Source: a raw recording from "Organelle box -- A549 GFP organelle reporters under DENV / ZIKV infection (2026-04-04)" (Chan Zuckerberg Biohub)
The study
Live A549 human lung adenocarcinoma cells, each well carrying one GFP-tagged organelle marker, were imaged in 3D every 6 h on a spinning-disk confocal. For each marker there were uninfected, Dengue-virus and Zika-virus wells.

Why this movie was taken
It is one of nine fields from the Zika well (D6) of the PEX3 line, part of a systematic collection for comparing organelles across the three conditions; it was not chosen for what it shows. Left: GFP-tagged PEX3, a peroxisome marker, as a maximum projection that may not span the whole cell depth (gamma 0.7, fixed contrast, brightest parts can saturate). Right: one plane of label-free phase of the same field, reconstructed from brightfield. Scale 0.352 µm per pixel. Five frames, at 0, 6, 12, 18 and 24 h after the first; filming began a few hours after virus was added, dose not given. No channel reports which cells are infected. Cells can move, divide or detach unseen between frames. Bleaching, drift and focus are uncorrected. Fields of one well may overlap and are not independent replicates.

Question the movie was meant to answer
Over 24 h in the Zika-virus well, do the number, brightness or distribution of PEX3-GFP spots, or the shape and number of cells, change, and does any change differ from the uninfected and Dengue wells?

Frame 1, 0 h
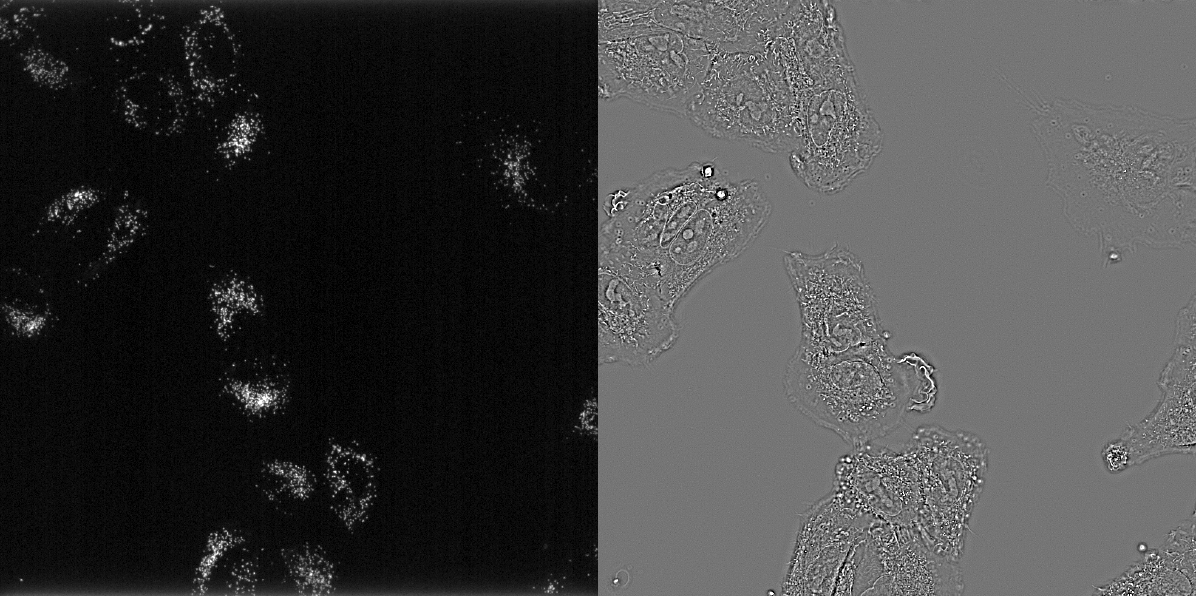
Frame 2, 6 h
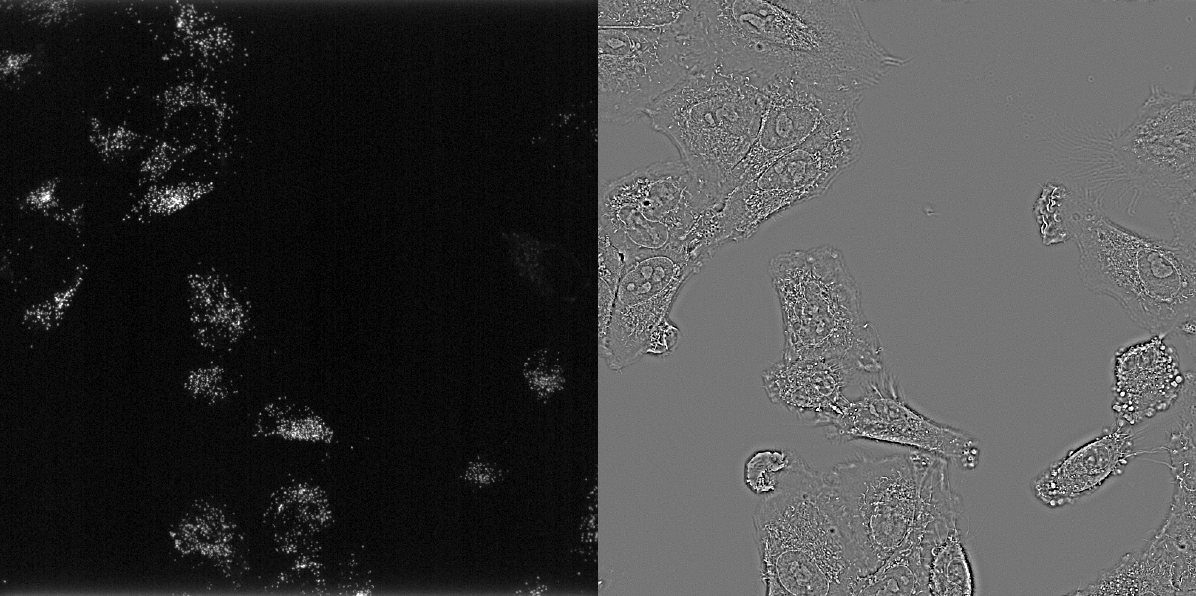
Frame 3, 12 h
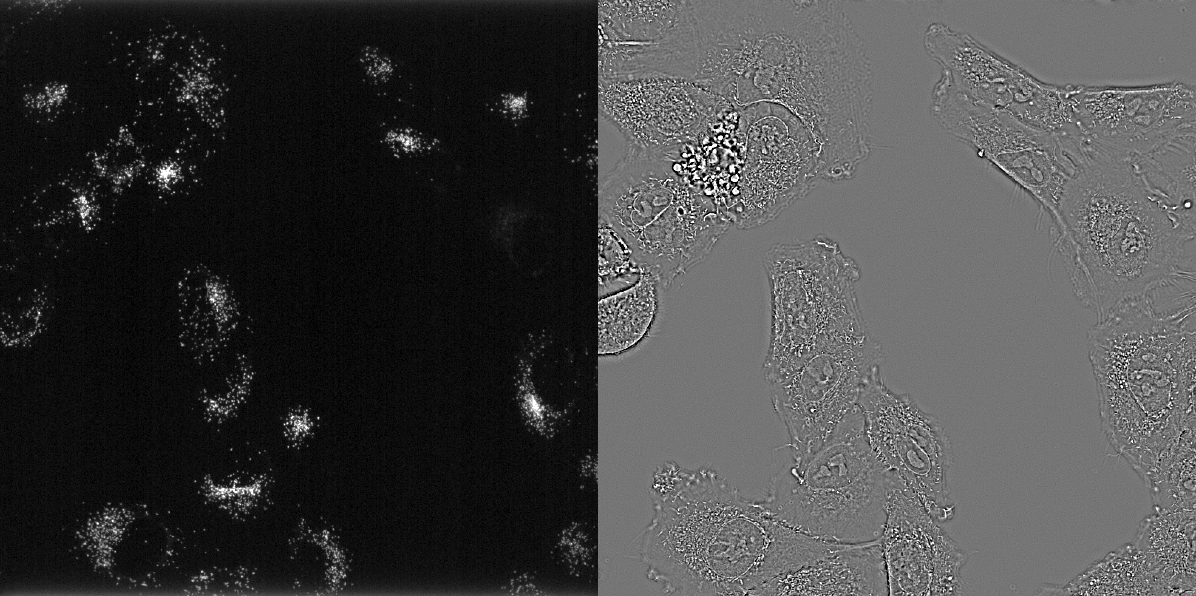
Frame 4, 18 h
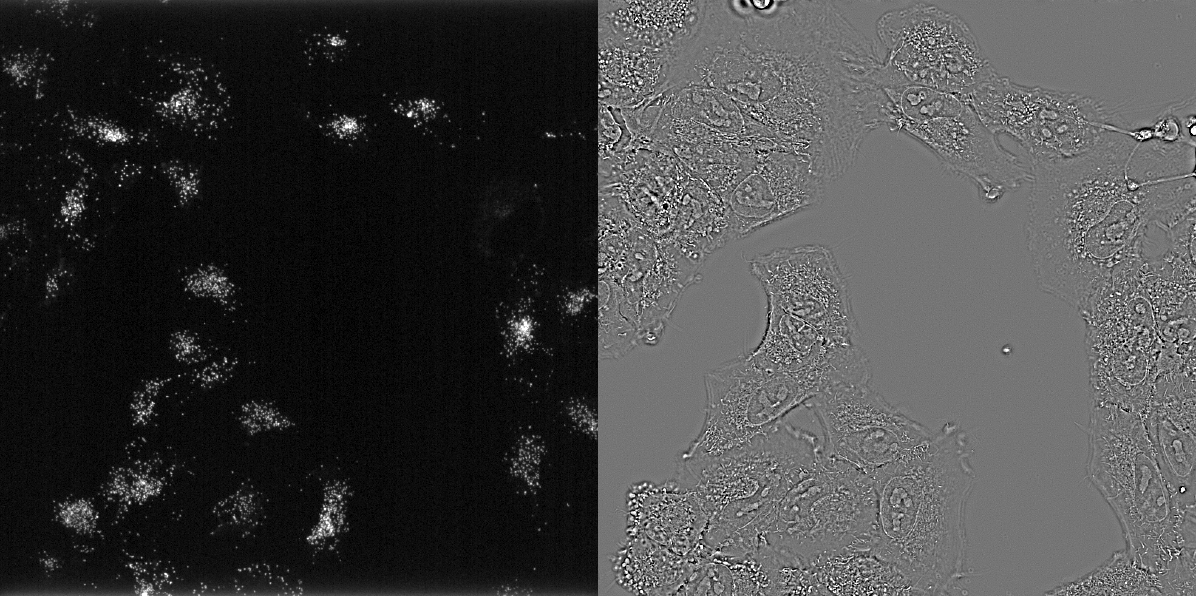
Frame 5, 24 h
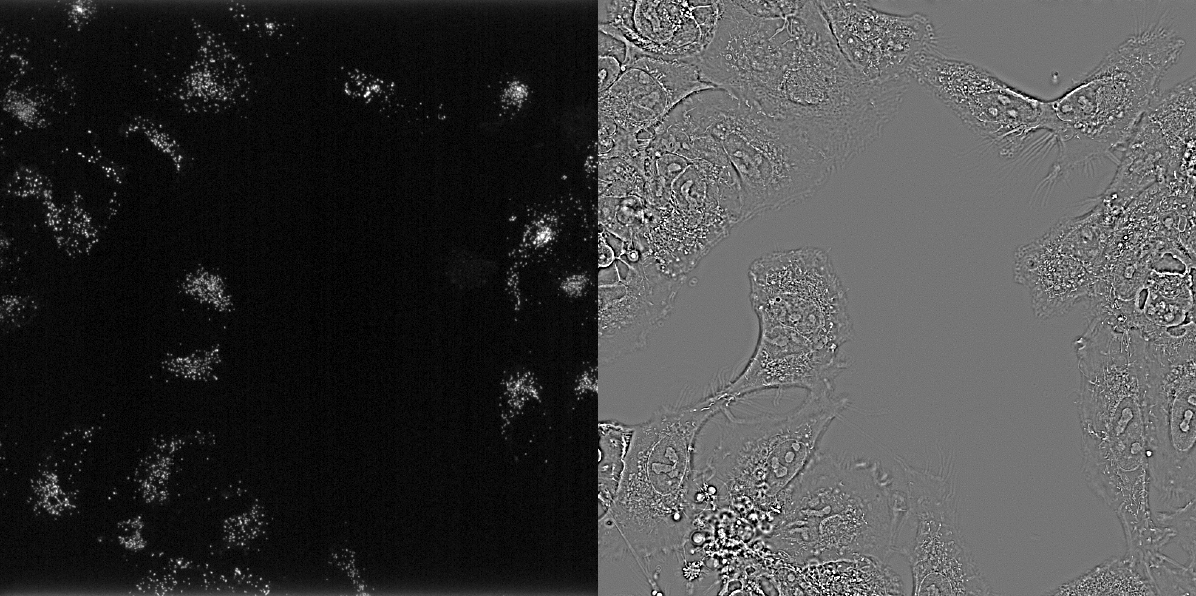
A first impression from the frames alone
A spread, motile cell with diffuse PEX3-GFP haze and almost no peroxisome puncta. Seen: from 6 to 18 h one spread cell with a normal nucleus shows only weak haze that outlines the nucleus, while neighbours in the same projection have bright puncta. At 24 h the faint patch lies over a compact, granular-looking cell. Established: PEX3 can enter the ER in human cells, and without mature peroxisomes some PEX proteins go to other membranes. Inference: the cell may lack peroxisomes and hold PEX3 in the ER, may be a reporter-low cell, or may be only autofluorescent. A missed focal depth is unlikely to explain three or four time points. A living cell without import-competent peroxisomes would be a strong phenotype, whether viral or clonal.

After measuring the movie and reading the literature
One cell with a glow but no bright peroxisome spots
In one Zika-well field, one living, moving cell (two such patches by 24 h) shows only a faint glow where its neighbours show bright peroxisome spots; the cause is untested, a faulty or weakly made tag is likelier than missing peroxisomes, and nothing ties it to the virus.

What cannot be tested comes first. There are no parental cells, no GFP antibody, no second peroxisome or ER marker, and no sign of which cells are infected. The film shows a pattern; its cause is inference.

The pattern is real. In this A549 line, PEX3-GFP normally marks dozens of bright spots around the nucleus. One spread, motile cell with a clear nucleus shows weak haze instead at 6, 12 and 18 h, and a like cell lies close by at 24 h. Mean haze is 11.6-14.5 at 6-18 h, over a smoothed background SD of 1.3-1.5. Of 871 GFP cluster-frames in six movies, 4 had no strong spot nearby, and all 4 are this cell. Faint maxima (9-22) remain. Its dimness alone is not unique: some cluster windows are dimmer.

At 24 h there are two hazy patches, not one, and together they match the 18 h cell in area (2857 against 2852 px) and nearly in haze (35,992 against 38,979). Division would explain this. But a hazy patch already sits at the right edge at 18 h, so a second cell may have walked in.

What is the haze? It spares the nucleus, follows granular cytoplasm (r 0.51-0.69) and traces an arc round the nucleus. I first favoured autofluorescence. A texture-matched test went against that: median 9.4 in the most granular areas of this cell, 1.0-1.7 in spot-free areas of other cells, uninfected included. The test is imperfect, because spots crowd the perinuclear zone where autofluorescence is strongest. Small haze patches in spot-rich cells of all wells may be spot blur. I therefore put about 0.6 on an abnormal reporter (absent, mistargeted or very dim) and about 0.2 on peroxisomes absent or unable to hold PEX3, with the tag in other membranes, as ER-targeted PEX3 does in PEX16-deficient cells (PMC4172262).

A viral cause is unlikely. The cell is spot-poor at first sighting and does not progress; published Zika loss is partial and reported at 48 h in astrocytes (PMC6678468). No other opened movie has such a cell (0 of 5), though injected haze was recovered in 627 of 629 open-area and 84-95% of crowded trials. One cell cannot compare wells. Zika fields do have fewer spots per textured area than uninfected ones, but already at 0 h and with one well each.

Could processing make it? Gamma 0.7 makes haze look stronger; I inverted it. Downsizing may merge dim spots into haze. An incomplete projection is unlikely, since neighbours are sharp in all four frames, but without the z-stack is not excluded. The record reports no results, and no paper was found.

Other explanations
1. Peroxisomes truly absent or unable to take PEX3, with PEX3-GFP in ER/nuclear envelope or other membranes: about 0.2. For: nuclear arc; haze about six times that of texture-matched cytoplasm elsewhere; ER-targeted PEX3 stays in the ER of PEX16-deficient cells. Against: low total signal; 9-22 weak maxima; no second marker. Untested.
2. Zika-induced loss of peroxisomes: about 0.03. Against: spot-poor already at 6 h of filming, no progression, ordinary spot contrast alike across wells (medians 56-69), published loss partial (60-70% at 48 h in astrocytes). For: spots per textured area are lower in Zika fields (1290-2025) than uninfected (1876-2395), and lower again than Dengue (2255-2489), but already at 0 h, one well each and density differs. Infection unreported.
3. Focus or incomplete projection: about 0.05. Neighbours sharp in four frames; z-stack not available, so not fully excluded.
4. Bleaching, drift, splicing: about 0.02, no sign seen. Remaining 0.1: undetermined, e.g. an unusually autofluorescent stressed cell with silenced reporter.

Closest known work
Nearest opened for the seen pattern: PMC4172262 (passages). PEX3-GFP goes mainly to peroxisomes, to mitochondria too at high expression; ER-targeted PEX3 stays in the ER of PEX16-deficient cells. Same protein off its organelle; differs: engineered, other cells, high expression, whereas this cell is dim.
PMC6678468 (passages): Zika reduces peroxisomes 60-70% at 48 h in fetal astrocytes; PEX3 and others fall from 24 h. Same virus and organelle; differs: fixed, infection marked, population averages.
PMC8874546 (opened): Zika capsid overexpression reduces peroxisome abundance in A549. Same cell line; differs: no infection in that test, partial loss.
PMC3844471 (passages): mosaic fibroblasts with and without catalase-containing peroxisomes. Same cell-to-cell difference; differs: known mutations, matrix import.
Not opened: PMC5064655 (abstract), human PEX3 inserts into the ER; PMC4417590 (abstract), silencing of a lentiviral GFP transgene; the construct used here is unknown.
Left as new: only one live example, cause unknown.

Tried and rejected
Haze detector without flat-field: mostly flagged illuminated corners; replaced. Floor in dense perinuclear areas: undecided, spot blur fills it. ZIKV_3 and ZIKV_7 hits: glow beside clusters. Division as an established event: dropped after the 18 h edge patch. Autofluorescence as a confident sole cause: lowered after a check. Spot counts per textured area: not used as a viral effect. Link to the 0 h spot-rich cell: untraceable at 6 h spacing.

